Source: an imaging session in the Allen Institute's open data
# A pause and a rebound after each picture in the visual cortex of a still mouse

A picture flashed at a mouse ought to raise activity in its visual cortex. In this animal, sitting still and watching a picture repeat, average activity was highest more than a third of a second after the picture had gone. A flash typically set off the same sequence: a small response to the picture's arrival, a larger one to its removal, a pause throughout the recorded column, and then a rebound while the screen was blank. When the mouse walked, even slowly, the pause and rebound disappeared.

Beneath this shared rhythm, most cells carried some information about which picture was present, and a minority responded strongly. They did so all hour, even for two pictures that the mouse almost never answered.

## The circuit and the experiment

Primary visual cortex receives signals from the eye by way of the thalamus, mainly in layer 4. That layer drives layers 2 and 3 above it, and layer 5 below sends output to other brain structures.

The session followed 3,281 neurons in one seven-month-old female, at eight depths from 50 to 310 µm in a column 400 µm wide. Excitatory and inhibitory neurons both carried a fast calcium indicator, jGCaMP8s, concentrated in the cell body, and the two classes cannot be told apart here. Each depth was imaged about 11 times a second. Activity is given as percentage change in fluorescence (ΔF/F).

The mouse was in training, at the first stage of the protocol that uses natural photographs. One of eight pictures appeared for 250 ms every 750 ms, with grey in between, and licking within 750 ms of a change of picture earned water. Five minutes of grey came before and after the hour-long task, and a film closed the session. The mouse worked for about 23 minutes, reporting 51 of 97 changes, and afterwards reported only 7 of 193. Another 22 changes came with free water. It walked during 14% of flashes, typically at 3 cm/s.

All measurements below come from this one session. Other work and guesses are marked as such.

## 1. Most cells pause and rebound together

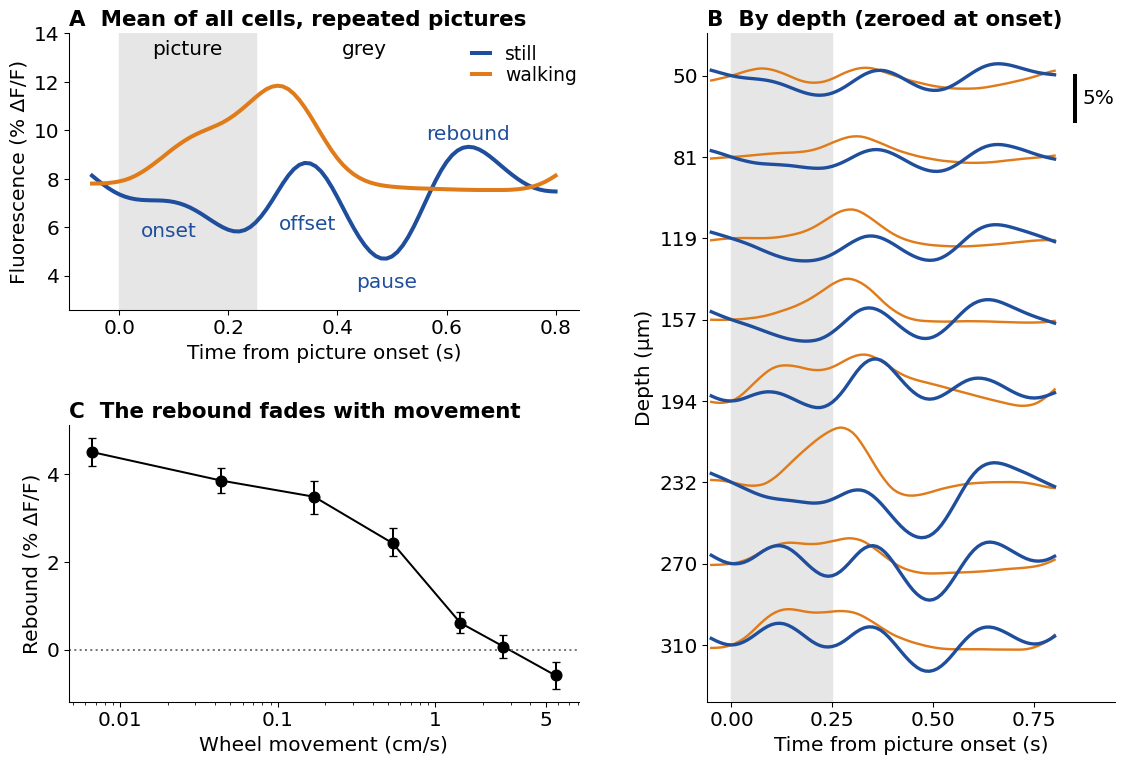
In the still mouse, the deeper cells peaked about 0.10 s after a repeated picture appeared, and the whole column peaked at 0.34 s, just after it vanished. Activity fell to a minimum at 0.50 s and rebounded to a peak at 0.63 s (panels A and B). The three beats make a rhythm of roughly 4 Hz, and nothing changed on the screen at the time of the third.

The rise from pause to rebound averaged 4.0% ΔF/F and was significant in 64% of cells. It followed all eight pictures. It was also visible on single flashes: it exceeded 2% after 71% of them, against 12% of equivalent moments on the plain grey screen. Population fluctuations at 3–5 Hz had 8 to 13 times more power during the flashes than during grey, so stillness alone did not produce the rhythm. Slower fluctuations grew almost as much, however, and the only sharp peaks lay at multiples of the flash rate. The rhythm is an evoked sequence, and need not be a self-sustaining oscillation.

The rebound belonged to the cells themselves. Cell bodies brightened about twice as much as the tissue around them, and 56% of cells kept the rebound when that surrounding glow was removed entirely.

The pause and rebound were timed from the picture's removal. On about three flashes in ten, the display held the picture for 233 or 267 ms instead of 250. That difference of 33 ms delayed the offset response by 33 ms, the pause by 40 ms and the rebound by 32 ms. Anticipation of the next picture is a weak explanation, since the rebound was already falling before that picture arrived, although no picture was ever omitted to test it.

Other work has described visually evoked 3–5 Hz oscillations that reduce the responsiveness of mouse cortical neurons (Einstein and colleagues, 2017) and has tied such rhythms to the loop between thalamus and cortex (Nestvogel and McCormick, 2022). A likely account is that the offset volley recruits inhibition, and that thalamic cells fire together as it wears off. The thalamus was not recorded, so this is an inference. The stimulus also supplies part of the rhythm, because a 250 ms picture places its onset and offset exactly one 4 Hz cycle apart.

## 2. Repeated pictures add no net activity

A repeated picture did not excite the still cortex overall. While it was on the screen, mean fluorescence fell by 0.9%, with 37% of cells declining and 16% rising. That fall mostly reflects the previous rebound fading, since firing inferred from the calcium signals rose slightly, by 9%, when the picture appeared. Over the whole flash cycle, inferred firing was 10% lower early in the task than on the grey screen before it, and 22% lower late in the task than on the grey screen afterwards. This hints at mild suppression, though it depends on a drifting baseline.

The rebound looked largely like the return of ongoing firing. It was strongest at the depth that was busiest on the grey screen, and it recruited much the same cells whichever picture had been shown. Activity patterns for different pictures correlated at 0.66 during the rebound, against 0.25 at onset. The rebound was not wholly generic, though. The picture could still be identified from it on 90% of flashes, perhaps helped by lingering calcium.

The end of the task gave a second hint of suppression. When the flashes stopped, with the mouse still, mean fluorescence doubled from 9% to 18% and took about 20 seconds to settle. Those first seconds were more active than 99.9% of equally long stretches in the task. This happened only once and could reflect surprise. It is also what a circuit would do if it had adjusted to an hour of repeated inhibition and was suddenly released.

## 3. Neighbouring depths respond differently

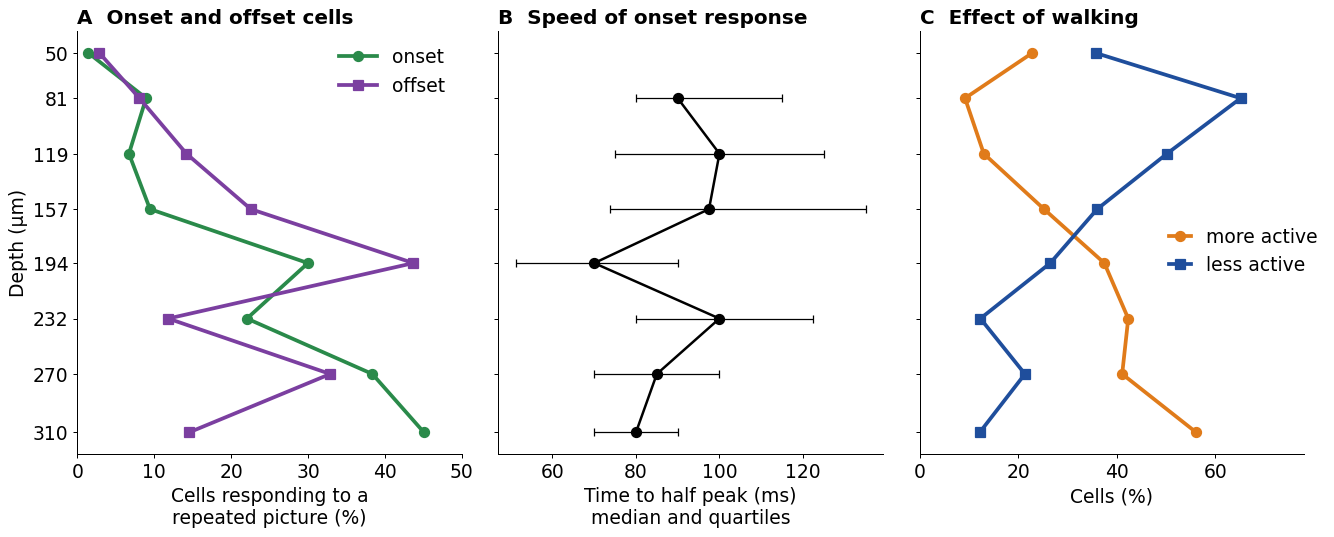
Cells at 194 µm behaved like an input layer. They reached half their peak in a median of 70 ms, against about 100 ms in the planes just above and below, although cells at 310 µm were nearly as fast (panel B). They were also the most likely to signal a picture's removal. Here 44% of cells gave a reliable offset response of at least 10% ΔF/F to one or more repeated pictures (panel A).

Only 38 µm deeper, cells of the same size behaved very differently. At 232 µm just 12% gave such offset responses. These cells had the highest ongoing activity and the largest rebound, 7.4% against 1.7% at 194 µm. They also had the noisiest signals and were relatively poor at distinguishing pictures. Fifty of them identified the picture on 51% of single flashes, where chance is 12.5%. Fifty cells managed 53% at 119 µm, 64% at 194 µm and 95% at 310 µm.

Responsiveness generally grew with depth. A newly changed picture, from at least one of the eight, strongly drove 25% of cells at 81 µm and 65% at 310 µm. Any single picture drove only about 9% of the column this strongly. A similar gradient is known for gratings (O'Herron and colleagues, 2020). Most of the remaining cells were still visual. More than 80% of all cells distinguished among the pictures to some degree, and at least half of those without a strong response followed the film reliably.

Onset and offset had largely separate tuning. Among 226 cells that responded to both, the favourite picture was the same for the two in only 10%, near chance. That figure ranged from 4% to 28% depending on the allowance made for lingering calcium. Known receptive fields would explain this. Removing a picture reverses every local change in brightness, so it should favour cells with the opposite arrangement of light and dark regions.

My guess is that 194 µm lies in layer 4 and that the two deepest planes, whose cell bodies are larger, reach layer 5. These depths are shallower than usual for those layers, and no anatomical marker confirms the assignment.

## 4. Walking removes the rhythm and shifts activity to deeper cells

During walking the rebound was −0.2%, effectively absent, and the cortex gave one broad response to each picture. Even fidgeting at under 1 cm/s nearly halved it (first figure, panel C). Walking abolished it both early and late in the session, so slow drift is not the cause.

While the pictures were flashing, walking also divided the column (second figure, panel C). At 81 µm, 65% of cells became less active and 9% more active. At 310 µm the balance was reversed, with 12% down and 56% up. The crossover lay between 157 and 194 µm, and the gradient survived removal of the surrounding glow. The deep increase seemed to need the pictures, which is hard to attribute to brain motion. In the one minute of walking on the grey screen, activity fell at every depth from 81 to 232 µm and barely changed below.

Tuned cells responded more strongly to their preferred picture during walking, at every depth with enough of them to test. The gain was 1.8-fold overall and about twofold in the upper planes. Upper cells therefore had a quieter background and a stronger signal at once. Their favoured pictures remained recognisable: a readout built from still periods named the picture on every walking flash tested.

Stronger visual responses during locomotion are well known. One plausible mechanism for the whole switch is that arousal depolarises thalamic cells, stopping their rebound bursts and letting them relay the picture steadily. Movement and arousal cannot be separated here, because pupil size was unavailable. The switch was also more complete than in some earlier work, where 5 Hz oscillations evoked by familiar stimuli persisted during movement (discussed by Gao, Lim and Chubykin, 2021).

## 5. Most adaptation takes one flash, and full recovery takes minutes

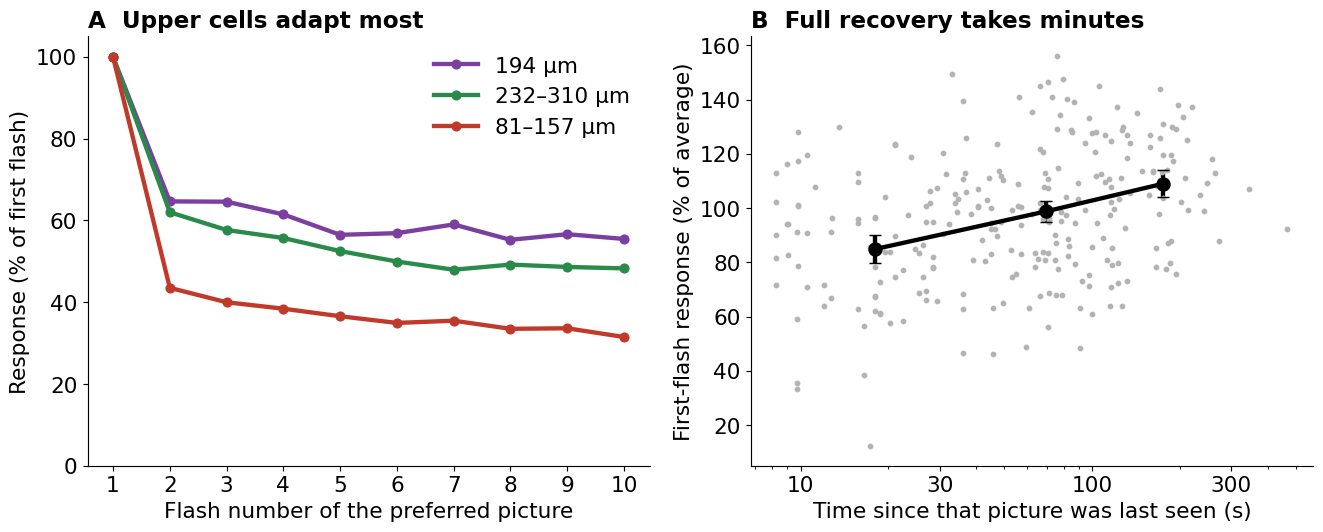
Cells driven by a new picture lost much of their response after a single showing. At 81–157 µm the second flash evoked 44% of the first rise in fluorescence and the tenth evoked 31%. At 194 µm the corresponding figures were 65% and 55%, and deeper cells were similar (panel A). Upper cells carried more calcium over from one flash to the next, which roughly doubles this apparent gap. Allowing for that, the second flash evoked 58% in upper cells and about 70% in lower ones. The difference held among cells with similar response sizes. Each cell had its own characteristic degree of adaptation, which correlated at 0.76 between separate sets of trials. Only 3–4% of responsive cells grew reliably with repetition.

Most of the response came back within tens of seconds, but a trace of the picture lasted much longer (panel B). A picture returning within 30 seconds evoked 85% of its average first-flash response. After 30 to 120 seconds it evoked 99%, and after more than two minutes 109%. Neither movement nor time in the session explained this relation.

Adaptation may be enough to make a change stand out. In the still mouse a new picture raised mean fluorescence by 3.2%, where a repeated one produced no rise. Depression at successive synapses would explain why upper cells adapt somewhat more than their presumed input layer. The slow recovery suggests a second, longer-lasting process. Neither requires the cortex to make an explicit prediction, though this task cannot rule one out.

## 6. The cortex registers changes that the mouse misses

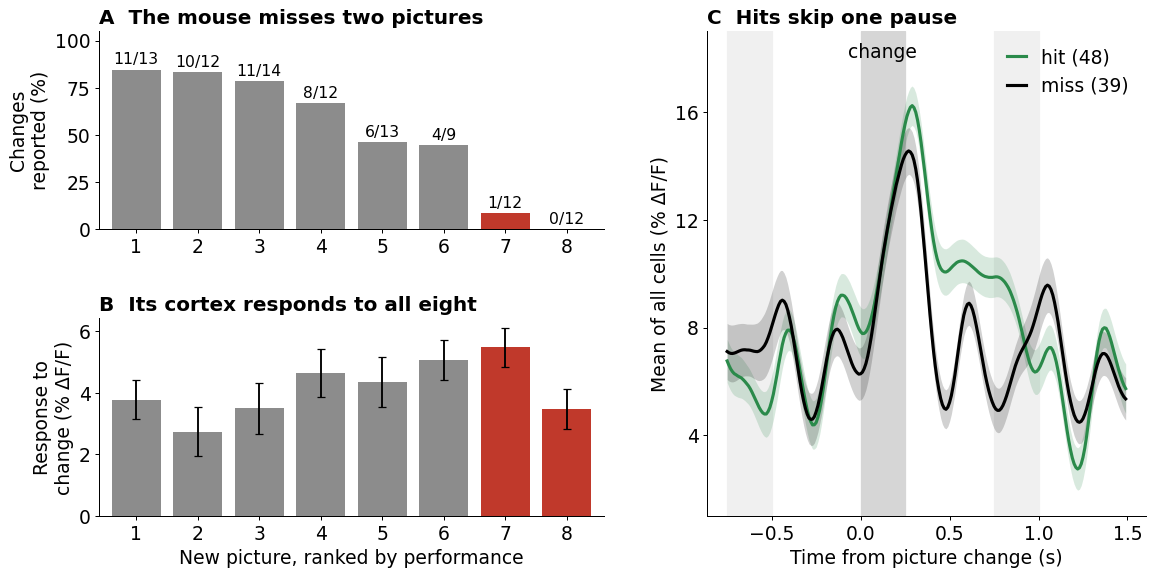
Even while it was working, the mouse almost never reported changes to two of the pictures. It answered 1 of 24 such changes, against 50 of 73 for the other six (panel A). Differences this large among pictures never arose in 20,000 shuffles. Lapses of interest do not explain them. In stretches with successful trials shortly before and after, the counts were 1 of 13 and 35 of 45.

This patch of cortex had no such blind spot (panel B). Over the hour, the two pictures evoked a mean change response of 4.5%, against 4.0% for the others. They recruited 11% and 8% of cells, against 7–10% for the rest. A readout of the first quarter second of activity detected 23 of those 24 changes, while wrongly flagging 7% of repeats. Over the whole hour it detected 88% of the changes that the mouse reported and 83% of those it missed.

The failure therefore probably lies in how the signal is used. A mouse at this stage may be licking to particular features without having learned a general rule of change. It might also rely on a part of the visual field that this column does not cover.

Hits and misses did differ later in the trial (panel C). On misses the column paused and rebounded as usual, by 3.2%. On hits the pause was skipped and the rebound was 0.1%. This probably reflects the launch of a response. The wheel began to move about a quarter second after the change, ahead of the lick at half a second, and mistaken licks to repeated pictures also weakened the rebound. Licking alone did not block the rhythm, which was back on the very next flash, as the wheel came to rest and the mouse drank.

The rhythm was not a mark of disengagement. The rebound was 4.7% while the mouse was working and 4.2% in the 17 minutes after it quit, and it faded to 2.6% only in the last ten minutes. It was no smaller before hits than before misses.

## 7. Preferences hold for the hour

Of 697 cells that were tuned in the middle of the task, 76% had the same favourite picture in the first and last twenty minutes. Trial-to-trial noise alone would have given 82%, so there was real drift, but little of it. Response strength moved somewhat more. About 9% of these cells doubled their response and 8% halved it, against roughly 3% each by chance.

These changes did not disturb the population's message. A readout of all cells built from the first twenty minutes identified the picture on every flash of the last twenty.

The broad response to change did fade. Averaged over all cells, it fell from 7.0% in the first ten minutes to 3.4% in the last ten, while the best-tuned cells kept about 95% of their response. The imaging planes shifted by no more than 1.5 µm. Habituation or waning motivation may remove a diffuse component and spare the selective one, but the two causes cannot be separated here.

## 8. Cells that like the same picture fluctuate together

Two column-wide patterns stood out in the variability that the pictures left unexplained. The first, 8% of the variance, moved nearly all cells together. It closely followed the background glow and may be partly optical. The second, 5%, set upper cells against deep cells and followed movement, with a correlation of 0.72.

Smaller groups were defined by preference. In the still mouse, two cells favouring the same picture had a flash-to-flash correlation of 0.18 while that picture was being shown, against 0.07 for cells with different favourites. During other pictures the same pairs fell to 0.08, so much of the link may come from shared changes in visual drive, including unmeasured eye movements. A faint version nevertheless existed on the grey screen before the task began, 0.047 against 0.035, a gap larger than in any of 500 shuffles. It was still present afterwards, at 0.029 against 0.014.

These groups were intermingled in space. Cells nearly above one another shared a favourite 14% of the time, against 13% for all pairs. Similarly tuned neurons in mouse visual cortex are known to connect preferentially and to share inputs, and either could bind such scattered groups together.

## What remains open

This column carried two things at once: a stable description of the picture, and a widespread rhythm that depended on whether the mouse was moving. One session cannot show whether training created the rhythm, although familiarity is known to strengthen similar oscillations (Gao, Lim and Chubykin, 2021). Longer gaps and omitted pictures would show whether the rebound is a single event or the start of an oscillation that the next flash cuts short, and whether expectation plays any part.

